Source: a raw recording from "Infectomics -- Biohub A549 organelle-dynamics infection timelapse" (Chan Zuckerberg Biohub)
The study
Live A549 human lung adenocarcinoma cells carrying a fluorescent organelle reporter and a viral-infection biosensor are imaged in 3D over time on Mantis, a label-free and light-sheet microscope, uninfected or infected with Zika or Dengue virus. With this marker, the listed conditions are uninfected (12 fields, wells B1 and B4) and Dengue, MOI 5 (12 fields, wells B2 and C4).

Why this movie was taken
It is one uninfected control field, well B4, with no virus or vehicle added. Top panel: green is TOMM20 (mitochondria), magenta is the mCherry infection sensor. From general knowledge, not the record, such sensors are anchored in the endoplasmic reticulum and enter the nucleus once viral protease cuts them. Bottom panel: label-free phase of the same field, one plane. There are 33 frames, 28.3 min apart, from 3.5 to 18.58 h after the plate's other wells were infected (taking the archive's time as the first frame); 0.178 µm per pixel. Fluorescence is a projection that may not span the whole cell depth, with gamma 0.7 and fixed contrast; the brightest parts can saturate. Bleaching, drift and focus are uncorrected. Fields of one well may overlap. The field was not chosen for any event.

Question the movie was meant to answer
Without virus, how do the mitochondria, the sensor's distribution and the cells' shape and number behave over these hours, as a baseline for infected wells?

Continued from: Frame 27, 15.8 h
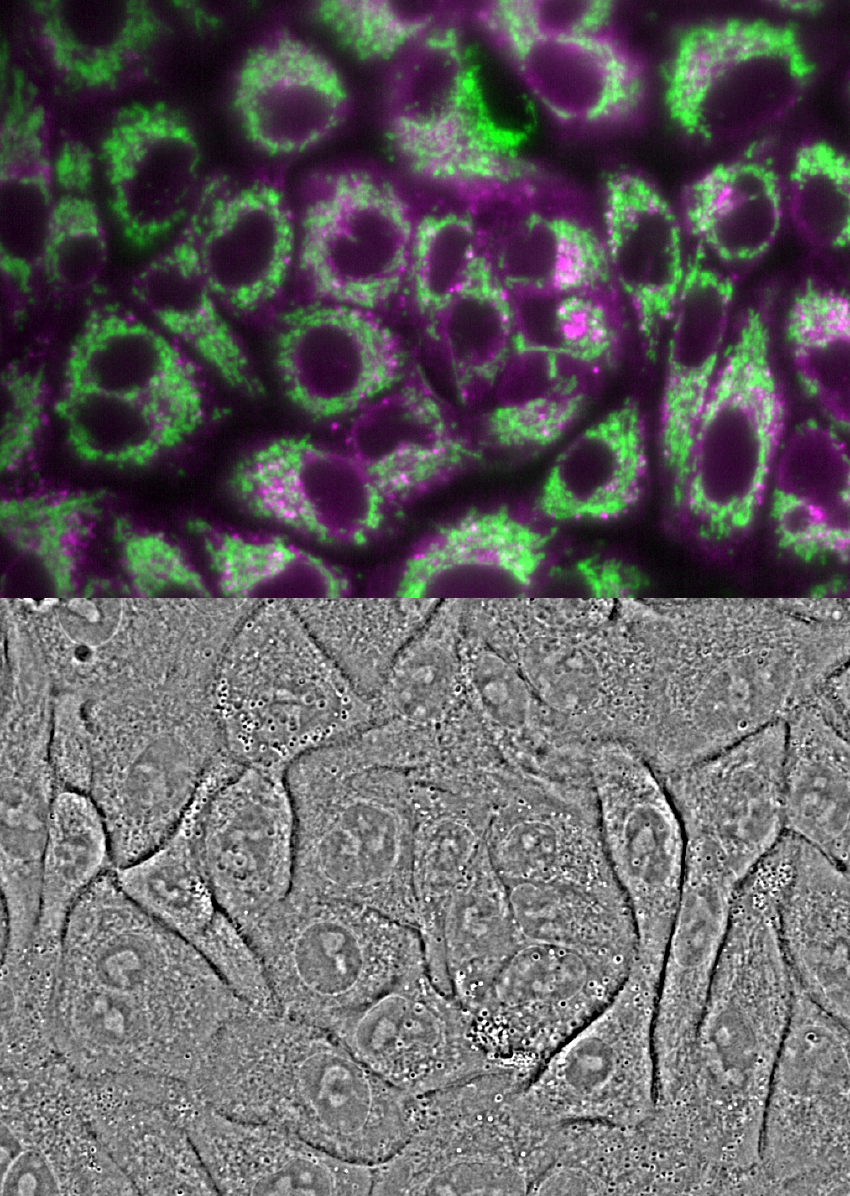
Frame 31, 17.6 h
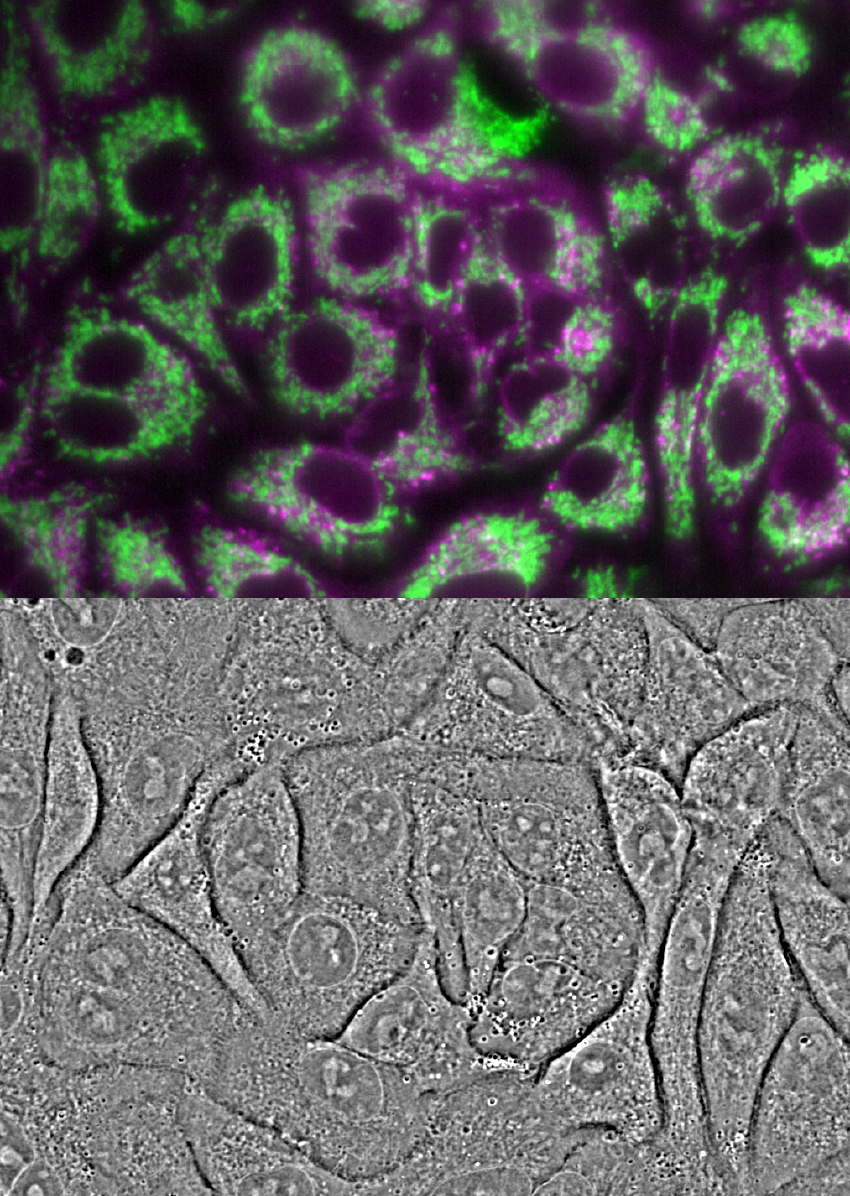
The sheet resumes division: the broad cell at the upper right, flat with a crescent of mitochondria at 15.8 h, is round by 16.2 h, two round daughters by 16.7 h and re-spreading by 17.2 h. Its TOMM20 turns granular but keeps a lopsided crescent when first rounded, and is spread through both daughters only at 16.7 h. By 17.6 h the lower daughter's puncta lie among compact mitochondria, probably lysosomes regrouping, with no clear nuclear entry.

Sensor clusters prove dynamic in interphase too. In the central group, one daughter's juxtanuclear patch spreads out, while the tight cluster below it loosens into separate puncta by 16.7 h and partly regathers by 17.6 h. Shifting balance between kinesin- and dynein-driven transport could explain this, though focus may contribute. Nearby nuclei stay dark.

Just below that cluster, the lower daughter of the 12 h division develops a nuclear fold: a short sensor-lined cleft at 16.7 h is a deep notch by 17.6 h. ER in an infolding of the envelope probably lines it, and pressure from crowded neighbours may shape it.

The cell at the former gap draws back into an angular shape, with TOMM20 entering a renewed upper process, so its earlier flattening was reversible. The binucleate cell remains undivided.

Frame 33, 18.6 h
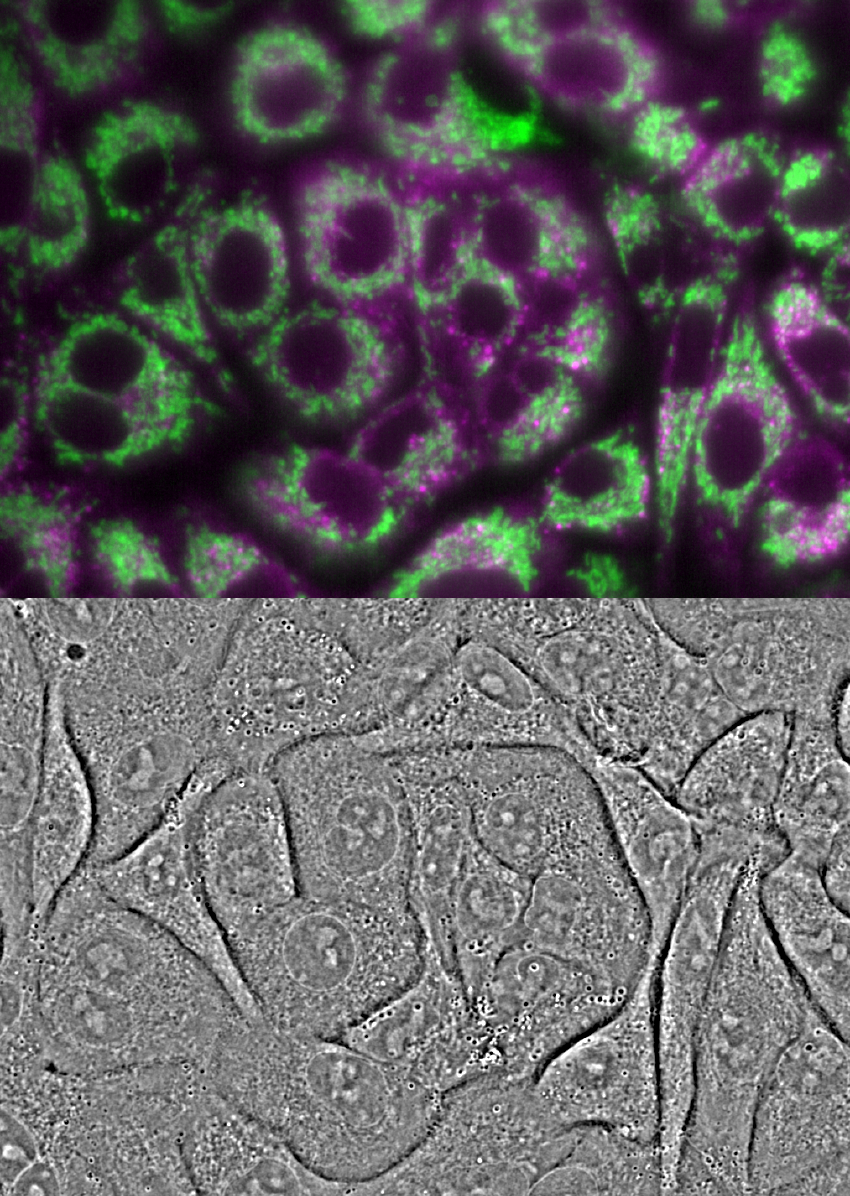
The sheet ends the movie spreading and rearranging, with no new division completed in view, though a rounded cell cut by the right edge from 18.1 h may be entering mitosis. The upper-right daughters born near 16.7 h flatten, their phase borders fade and nuclei become visible. The lower one's sensor puncta disperse instead of staying clustered, again without clear nuclear entry.

The angular cell at the former gap loses its upper process by 18.1 h and flattens against its neighbours, its mitochondria gathering beside the nucleus. This repeated extension and withdrawal suggests shifting balance between protrusion and actomyosin contraction. The tight sensor cluster in the central group also loosens, as expected if bidirectional transport moves lysosomes.

Just below that cluster, the nucleus that was already notched at 17.6 h folds further: a sensor line crosses it at 18.1 h and two lobes are seen at 18.6 h. The larger cell up and to the left has a nuclear notch with both TOMM20 and sensor in it. These are probably envelope folds holding ER, and in the second case mitochondria, another source of apparent nuclear signal without virus.

The binucleate cell remains undivided. After roughly ten divisions, weak nuclear haze persists in many cells, but sampled nuclei remain at about a third to 70% of their cytoplasm, so a nucleus brighter than its own cytoplasm would stand out from this baseline.

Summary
These uninfected A549 cells keep cycling, spreading and rearranging throughout. Ten divisions are visible, one of them cut by the bottom edge, scattered from about 4 to 16.7 h. Each cell rounds up and usually separates within about an hour, then its daughters flatten and re-adhere. TOMM20 shows mitochondria turning to grains in mitotic cells, then rebuilding threads around the new nuclei, consistent with mitotic fission followed by fusion. Interphase mitochondria stay perinuclear, forming rings, crescents or threads that follow cell shape.

Sensor puncta, probably lysosomal, scatter during mitosis. In several new daughters they first gather on opposite sides of the reforming nucleus, then often as one cluster beside it. They also gather and loosen in interphase, probably as dynein- and kinesin-driven transport shift in balance. They are mCherry rather than autofluorescence, because cells without the sensor on the same plate show none.

The cell-free gap holds near 240 µm² to 5.4 h, falls to about 130 by 8.2 h and 60 by 9.2 h, and is gone by 12.5 h, mostly through spreading neighbours and finally through a daughter of the 12 h division. A bordering cell repeatedly extends and withdraws processes. By 18.6 h the sheet is continuous, with no obvious cell death.

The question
The movie answers this largely. It shows a healthy, dividing baseline: cell number rises, shapes change reversibly, and mitochondria remain perinuclear except around mitosis (3.5 h against 18.6 h; rounded cell at 7.3 h; daughters at 12.5 h).

For the sensor, nuclei carry a haze but do not concentrate it: those sampled at 3.5 and 18.6 h hold about 30 to 70% of the signal in their own cytoplasm. The lower-left nucleus followed after division rises to about 75% by 7.3 h, roughly matches its cytoplasm at 10.1 h and clears by 12 h; its mother was hazy before dividing, so overlying ER or cytoplasm is likely, with leaky release not excluded. Puncta flanking new nuclei at 14.3 h leave the nuclei dark. In a Dengue-infected field of the same plate, most sampled nuclei equal or exceed their cytoplasm by 18.6 h and many saturate, with bright area rising from about 10 h. A similar ER-anchored reporter in other cells moved into nuclei from about 8 h of Dengue infection and not in mock cells [PMC9640912]. With one field here, cells crossing its edges and uncorrected bleaching or focus, the movie gives no division rate or firm intensity threshold.

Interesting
1. The central cells form a compact island by 18.6 h, with faint internal borders and a smooth common edge. Local divisions contributed cells, so it may be partly clonal, held by cadherin adhesion or a shared actomyosin cable. The island is clear; its cause is a guess. Lineage tracing, E-cadherin and myosin staining, and myosin inhibition would test it.

2. One large central cell gathered its sensor puncta beside the nucleus by 10.6 h and rounded by 11.0 h. Clustering may accompany mitotic entry, but interphase cells cluster too, so confidence is low. Lysosome, centrosome and cell-cycle reporters, with dynein inhibition, could show whether it precedes division reliably.

3. A binucleate cell, present from 3.5 h, never divides, while an upper-right cell with two unequal nuclei, or one deeply lobed nucleus, rounds at 7.3 h and divides by 7.7 h. Extra centrosomes after failed cytokinesis can stabilise p53 and arrest cells [PMC5287111], but other work finds no checkpoint for tetraploidy itself [PMC554097], and the recording is shorter than a typical cell cycle. Binucleation is clear and arrest is not. Longer tracking, DNA content and p21 staining would help.

